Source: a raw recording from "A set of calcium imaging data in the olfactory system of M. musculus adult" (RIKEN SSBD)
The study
In vivo two-photon GCaMP imaging of sensory neuron cell bodies, their axon terminals in glomeruli, and mitral/tufted cells in adult mice. The collection was made to compare activity during nasal airflow (natural breathing, artificial sniffing or continuous flow) and during odors at several dilutions.

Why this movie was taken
It is one trial of a concentration series (guaiacol dilutions, acetophenone, blank) in a living, tracheotomized mouse. GCaMP3 reports calcium in mitral/tufted cells, inferred to be dendrites in glomeruli. Odor and dilution (guaiacol 1:100) are inferred from the file label; artificial sniffing at one cycle per 0.6 s is also inferred. Both panels show the same 505 x 24 µm strip. Top: fluorescence (gray, lightly smoothed). Bottom: dF/F against the mean of 48-53 s, with 4 µm blur: black no change, red +30%, yellow +80%, white +150% or more, blue -25%, cyan -50%. 198 frames, 0.111 s apart, each the mean of 3 scans, cover 48.0-69.8 s of a 73 s recording. Stimulus times are not recorded; onset near 55 s is inferred from other sampled trials, and offset is unknown. Detector offset, motion and bleaching are uncorrected.

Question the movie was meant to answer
Does calcium signal in this strip change during the odor trial and, if so, where, when and in which direction?

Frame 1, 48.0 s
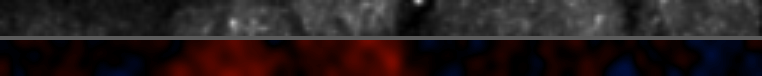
The strip probably crosses several glomeruli of the olfactory bulb, where mitral and tufted cells spread their apical dendritic tufts. In mice, sensory neurons expressing the same odorant receptor converge on a glomerulus and release glutamate onto these tufts. Calcium then enters through NMDA receptors and voltage-gated channels, and GCaMP3 brightens. Periglomerular and short-axon cells inhibit both the sensory terminals and the tufts, so an odor can excite some glomeruli while suppressing others. Because the mouse is tracheotomized, nasal airflow is uncoupled from breathing, and artificial sniffs, probably every 0.6 s, deliver the odor. The trial asks which tufts guaiacol drives up or down.

The tufts are now in their pre-odor state, assuming onset near 55 s. Resting GCaMP3 fluorescence outlines textured patches of neuropil split by dark gaps, probably glomerular borders or vessels. Calcium is not uniform: two adjoining patches beside the most prominent gap sit about 7-8% above their own 48-53 s mean, while the neuropil beyond it stays near baseline with small, scattered deviations. (Because detector offset is not subtracted, true fractional changes are larger than those quoted.) Those two patches may be following airflow or firing spontaneously; slow drift or bleaching could also raise the first frame, though their sharp edge at the gap favours a local signal. One frame cannot separate these.

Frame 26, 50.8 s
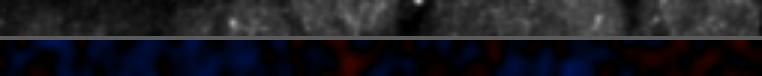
The tufts are pulsing at rest about every 0.6 s, the inferred artificial-sniff cycle, with no sustained change before the presumed odor. In the two patches beside the prominent gap, calcium swings from about 8% below to 8-10% above its mean, cresting near 48.5, 49.1, 49.7 and 50.3 s; they are now just past a trough. The first frame's elevation was one such crest, so drift or bleaching did not cause it.

The two patches crest almost together, which suggests shared airflow timing. Olfactory sensory neurons are known to respond to airflow as well as odor, and plugging a nostril lowers resting glomerular calcium in awake mice (PMC13116878); ambient odor in each sniff could add. The pulse is glomerulus-specific in size: the middle tufts swing about half as much, and the tufts beyond the second gap weakly. The dim neuropil at the far end follows roughly 0.1 s later, though dF/F is noisy where resting fluorescence is low. Tufts beyond the second gap rose once, by about 7%, at 50.2-50.4 s, perhaps a spontaneous burst. Axial motion at the pump rate could mimic the rhythm, but should not so largely spare neighbouring tufts. Any guaiacol response must exceed these swings or outlast a sniff.

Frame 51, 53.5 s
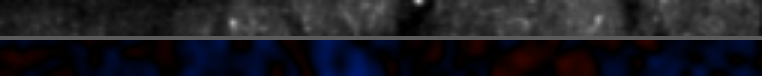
The tufts keep following the sniff-like rhythm, with no odor-like change. The two patches beside the prominent gap crest at about 50.9, 51.5, 52.1, 52.8 and 53.3 s and dip midway between, each time returning to about 8% below their mean. Averaged over a cycle, no tuft group departs from rest by more than about 3%, and both patches are now falling from a crest.

The two patches move together but not identically. The patch beside the gap leads its partner by about 0.04 s, so near 52.2 s the farther patch and the middle tufts were still high while it had already returned to baseline. Small, repeatable delays of this kind suggest that each glomerulus has its own sniff phase on a shared airflow drive, set perhaps by the airflow sensitivity or location of its sensory neurons; local inhibition could also contribute.

The tuft texture keeps its place to within about 0.4 µm, so lateral movement does not explain the rhythm. GCaMP3 smooths each burst but is fast enough here to resolve successive sniffs, and the regular timing leaves little need for spontaneous bursting as the main cause.

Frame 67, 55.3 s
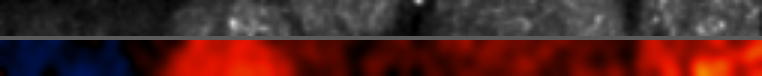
Two groups of tufts have abruptly become excited, the first change to exceed the resting sniff swings and probably the start of the guaiacol response. Until 54.9 s the strip only pulsed, with ordinary crests near 54.0 and 54.5 s; at 53.9 s the patch beside the prominent gap reached about 11% while its partner barely rose. Between 55.0 and 55.2 s, calcium jumped to about 35% in the patch farther from that gap, and to about 30%, with spots near 50%, in tufts beyond the second gap, at the opposite end from the dim neuropil. Both have since eased slightly.

The jump coincides with the next expected resting crest, near 55.1 s, so this is probably the first odor-laden sniff driving sensory neurons whose glutamate depolarizes these tufts. The most active spots beyond the second gap are probably dendritic branches or small superficial tufted cells. Tuft texture brightens in place, which argues against motion.

The patch beside the prominent gap reached only about 15%, little more than an ordinary crest, and the middle tufts about 12%, so odor drive there is not yet established; modest input or out-of-focus light could explain it. The dim neuropil stays about 4% low and misses its expected crest, but this is too small to prove odor-evoked inhibition.

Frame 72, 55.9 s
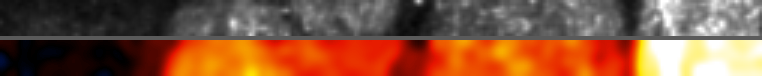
The guaiacol response is spreading, and the tufts are joining in sequence. After a brief plateau to 55.4 s, calcium stepped up again at 55.5 s in the two groups that responded first. Beyond the second gap it passed 150% in places, brightest in an oblique process that is probably a dendrite. The patch beside the prominent gap joined at 55.5 s, and the tufts between the two gaps at 55.6-55.7 s, each reaching about 45%. These groups were therefore late rather than barely driven.

Glomeruli whose receptors bind an odorant more tightly generally fire earlier and harder, which could explain this order; lateral excitation or delayed mitral recruitment could too. The middle tufts stayed low while their neighbour surged, so scattered light is not the main cause. The second step falls one resting cycle after the first, so it probably marks the next sniff.

Both patches beside the prominent gap have since eased slightly. The dim neuropil has returned to baseline, further weakening the case for inhibition.

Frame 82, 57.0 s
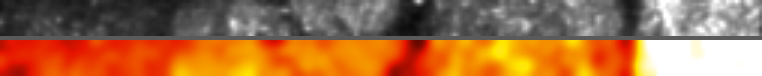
The guaiacol response is riding on the sniff rhythm already present at rest, now with larger swings, and the dim far-end neuropil has joined last. Calcium in the two patches beside the prominent gap crests near 56.2-56.3 s, sags by 56.6 s and crests again near 56.9 s. The middle tufts and those beyond the second gap crest slightly later, near 56.4 and 57.0 s. The spacing of about 0.6 s matches the resting cycle and supports my guess that the 55.5 s step was another sniff. At rest the patches and middle tufts crested within about 0.05 s; odor has widened the lag to 0.1 s or more. The staggered peaks suggest that odor gives each glomerulus its own sniff phase, set perhaps by receptor affinity and local inhibition, although larger GCaMP3 signals may also peak later; a strip-wide motion artifact would peak everywhere at once.

The far-end neuropil stayed at or just below baseline until about 56.1 s, rose weakly by 56.3-56.4 s, then reached about 30-40% by 57.0 s. Weakly tuned sensory input may need several sniffs to summate; lateral excitation is also possible. Excitation now replaces the suggested inhibition there.

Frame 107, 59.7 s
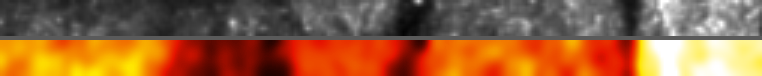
The glomeruli are now diverging under continued odor: an early responder is fading sniff by sniff while the last to join becomes strongly active. In the patch farther from the prominent gap, successive sniff crests shrink from about 66% at 56.9 s to 57, 43, 32 and 22%, reaching only 16% at 59.7 s, and the troughs sink almost to rest. The dim far-end neuropil climbs in the same sniffs, its crests growing from 37% at 57.0 s to about 80% at 58.7 s and 90% at 59.4 s. Its drive was therefore late rather than weak, although its low resting fluorescence makes amplitudes uncertain.

The loss runs over about five sniffs, so it is not just a trough. Sensory adaptation, GABAergic feedback onto the terminals, or lateral inhibition recruited by neighbours could weaken these tufts; calcium alone cannot distinguish them. In other mice, glutamate input to mitral/tufted tufts can itself adapt or facilitate over successive inhalations (PMC8059884), which could produce both trends here. The neighbours' rise argues against bleaching or odor offset.

The other tufts remain driven on every sniff. The patch beside the gap swings between about 25% and 55% with little loss, the middle tufts strengthen to crests near 75% and peak about 0.1 s after it, and those beyond the second gap stay highest, near 150%.

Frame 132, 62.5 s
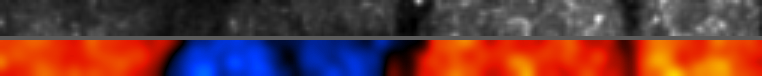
The odor-driven excitation collapses across the strip after 61.2 s, probably because guaiacol delivery ended, and the two patches beside the prominent gap fall into suppression. By 61.6 s calcium was dropping in all the other groups, and the patch beside the gap missed its next sniff crest. Tufts beyond the second gap fell from about 135% to below 30% at 62.2 s, then recovered to about 50%, perhaps with another sniff or residual odor. The far-end neuropil and middle tufts remain about 35-40% above rest, so recovery is glomerulus-specific.

The patch farther from the prominent gap had nearly lost its response beforehand: its troughs dipped just below rest from 60.2 s and its crests reached rest by 61.0 s, while its neighbours were still strongly excited. It then sank to about -20%. Its partner kept cresting at 53-58% on every sniff through 61.1 s before falling to about -15%. Lost excitation alone should return tufts to baseline; because that baseline includes sniff-driven calcium, this undershoot suggests that ongoing spontaneous or airflow-driven activity is suppressed. Lingering GABAergic inhibition, sensory adaptation or mitral/tufted afterhyperpolarization could contribute. Bleaching or defocus may deepen it, but the sharp borders favour local suppression.

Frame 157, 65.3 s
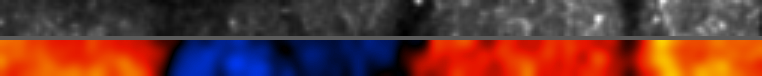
The odor-excited and suppressed tufts have settled into two lasting, opposite states, both still pulsing with the 0.6 s cycle. Calcium in the far-end neuropil and the middle tufts swings at about 25-45% above rest. Tufts beyond the second gap pulse more strongly, their crests growing from about 55% at 62.6 s to nearly 70% at 64.4 s, about 90% along the oblique process, and staying high; they are now at a trough. GCaMP3 in these tufts fell about 100% within a second after 61.2 s, so this plateau is not just old calcium clearing. Glutamate drive or recurrent mitral/tufted excitation must continue, perhaps because guaiacol lingers in the mucus after delivery ends.

The two patches beside the prominent gap remain about 10-20% below rest. They too pulse on each cycle, more weakly than at rest, with troughs when the tufts beyond the second gap crest, as at 64.4 s, and crests when these dip, as now. Different sniff phases could produce this alternation, and so could sniff-timed lateral inhibition. Several seconds of suppression is long for simple afterhyperpolarization; sustained GABAergic inhibition or lost sensory drive fits better, and a reduced sniff pulse would follow from either.

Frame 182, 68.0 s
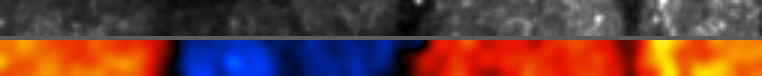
The tufts hold their two opposite states: the far-end neuropil stays about 37-52% and the middle tufts about 28-39% above rest, while both patches beside the prominent gap remain suppressed. Almost seven seconds after the 61.2 s collapse, this points to continuing drive and inhibition, or to lost sensory input, whether or not odor delivery has stopped.

Under these steady levels the 0.6 s cycle continues. The patch beside the gap swings between about -14% and -5%, and its partner between about -20% and -12%, cresting near 65.9, 66.5, 67.1 and 67.7 s. Tufts beyond the second gap do roughly the reverse, cresting near 65.6, 66.2, 66.7, 67.4 and 67.9 s, almost half a cycle apart. Far-end and middle tufts crest in between, roughly 0.15-0.2 s after the patches. Such a graded series of delays fits glomeruli that answer each sniff at their own phase; lateral inhibition through short-axon and periglomerular cells could add to it. Axial motion is a less likely source, because it would have to produce several different phases.

Slower trends are small: far-end calcium creeps up, the patch beside the gap edges toward rest, and the crests beyond the second gap ease slightly.

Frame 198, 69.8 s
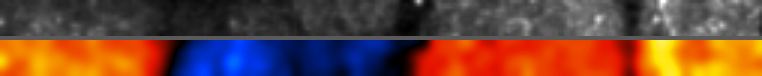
The opposite states last to the movie's end, and every tuft group is still cycling about every 0.6 s, in step with the inferred sniffs. Calcium in the patch beside the prominent gap alternates between about -12% and almost rest; its partner swings in step but lower, between about -20% and -10%. Tufts beyond the second gap do nearly the reverse, swinging between about 45% and 65%, highest along the oblique process. The middle tufts swing too, between about 28% and 45%, and the far-end neuropil between about 41% and 54%, both cresting between the other two phases.

Each sniff may excite one group, which inhibits its neighbours through short-axon and periglomerular circuits, but the intermediate phases suggest that glomeruli mainly respond at different points of the sniff. In other mice, suppressed mitral/tufted calcium was nearly always matched by reduced glutamate input, with little evidence for lateral inhibition (PMC8059884), so lost sensory drive is a strong alternative for the suppressed patches. Breathing continues through the tracheal tube, so periodic axial motion could also contribute.

In the blank trial of this strip the tufts only follow the sniff rhythm, and cycle averages stay within about 8% of rest. Guaiacol thus probably left glomerulus-specific excitation and suppression lasting at least 8 s after the 61.2 s collapse, although one blank trial and missing stimulus times limit certainty.

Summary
Olfactory sensory neurons sharing a receptor release glutamate onto the mitral/tufted dendrites of one glomerulus, while local interneurons inhibit both sides of that synapse. GCaMP3 reports the resulting dendritic calcium. From 48.0 to 54.9 s the tufts pulsed every 0.6 s, probably with artificial sniffs, by about 8% either way in the two patches beside the prominent gap and less elsewhere. Between 55.0 and 55.2 s, the tufts beyond the second gap and the patch farther from the prominent gap jumped about 30-35%. The patch beside the prominent gap followed at 55.5 s, the middle tufts at 55.6-55.7 s and the dim far-end neuropil after 56.2 s; by 57.0 s the whole strip was excited, reaching about 150% beyond the second gap. The farther patch then faded sniff by sniff from 57 s and lost its response by 61.0 s, while its neighbours stayed active. After 61.2 s excitation dropped broadly, and both patches fell below rest. Until 69.8 s the farther patch stayed 10-20% below rest and its partner moved between about -17% and almost rest, while the other tufts remained about 30-70% above it. The 0.6 s pulse continued throughout.

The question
Yes: calcium changes in every tuft group, in both directions. The movie shows where and when clearly. The 48.0 s frame shows a crest of the resting rhythm, 55.3 s the selective onset and 57.0 s strip-wide excitation. The 65.3 and 69.8 s frames show the two patches beside the prominent gap suppressed while the far-end, middle and second-gap tufts stay elevated. In the blank trial of the same strip the 0.6 s rhythm is present, but cycle averages stay within about 8% of rest, so airflow alone does not explain these changes. Small shifts in the blank between about 55.5 and 61.5 s, and drops near 61.3 s at two weaker guaiacol dilutions, support odor delivery from about 55 to 61 s. Causation by guaiacol is therefore likely, though stimulus times are not recorded and each condition was compared in one trial. Sharp borders and opposite directions argue against bleaching or lateral motion; axial drift could alter the depth of suppression, and the unsubtracted detector offset makes all percentages underestimates.

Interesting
1. Excitation turned into suppression in the patches beside the prominent gap. In the farther one, fading began during odor. At 1:2700 and 1:8100 the same patch stayed excited until about 61 s and only then fell to about -17%, so early fading may need strong odor, whereas the undershoot follows odor end. Adaptation, lost sensory drive or delayed GABAergic inhibition could do this. Imaging sensory terminals in the same glomeruli, then blocking GABA receptors locally, would test it.

2. Glomeruli joined in sequence over more than 1 s, the far-end neuropil last. At the two weaker dilutions the far end stayed near rest until about 61 s and rose as the others fell. Lower receptor affinity could delay it, but a response to odor end, or release from inhibition, fits the weaker trials too. I am fairly sure of the order in this trial, less so of amplitudes in dim neuropil. Repeats with different odor durations would separate these.

3. Tuft groups follow each sniff at different phases. At rest the patches and middle tufts crest within about 0.05 s; late in the trial the tufts beyond the second gap crest about 0.25 s after the suppressed patches, close to half a cycle, with the others in between. This favours glomerulus-specific sniff phases over simple push-pull lateral inhibition, with moderate confidence. Motion is unlikely to drive the rhythm, because in an acetophenone trial the farther patch loses its pulse while its neighbour keeps it. Recording sniff and breathing times, changing the sniff rate and silencing short-axon cells would help.

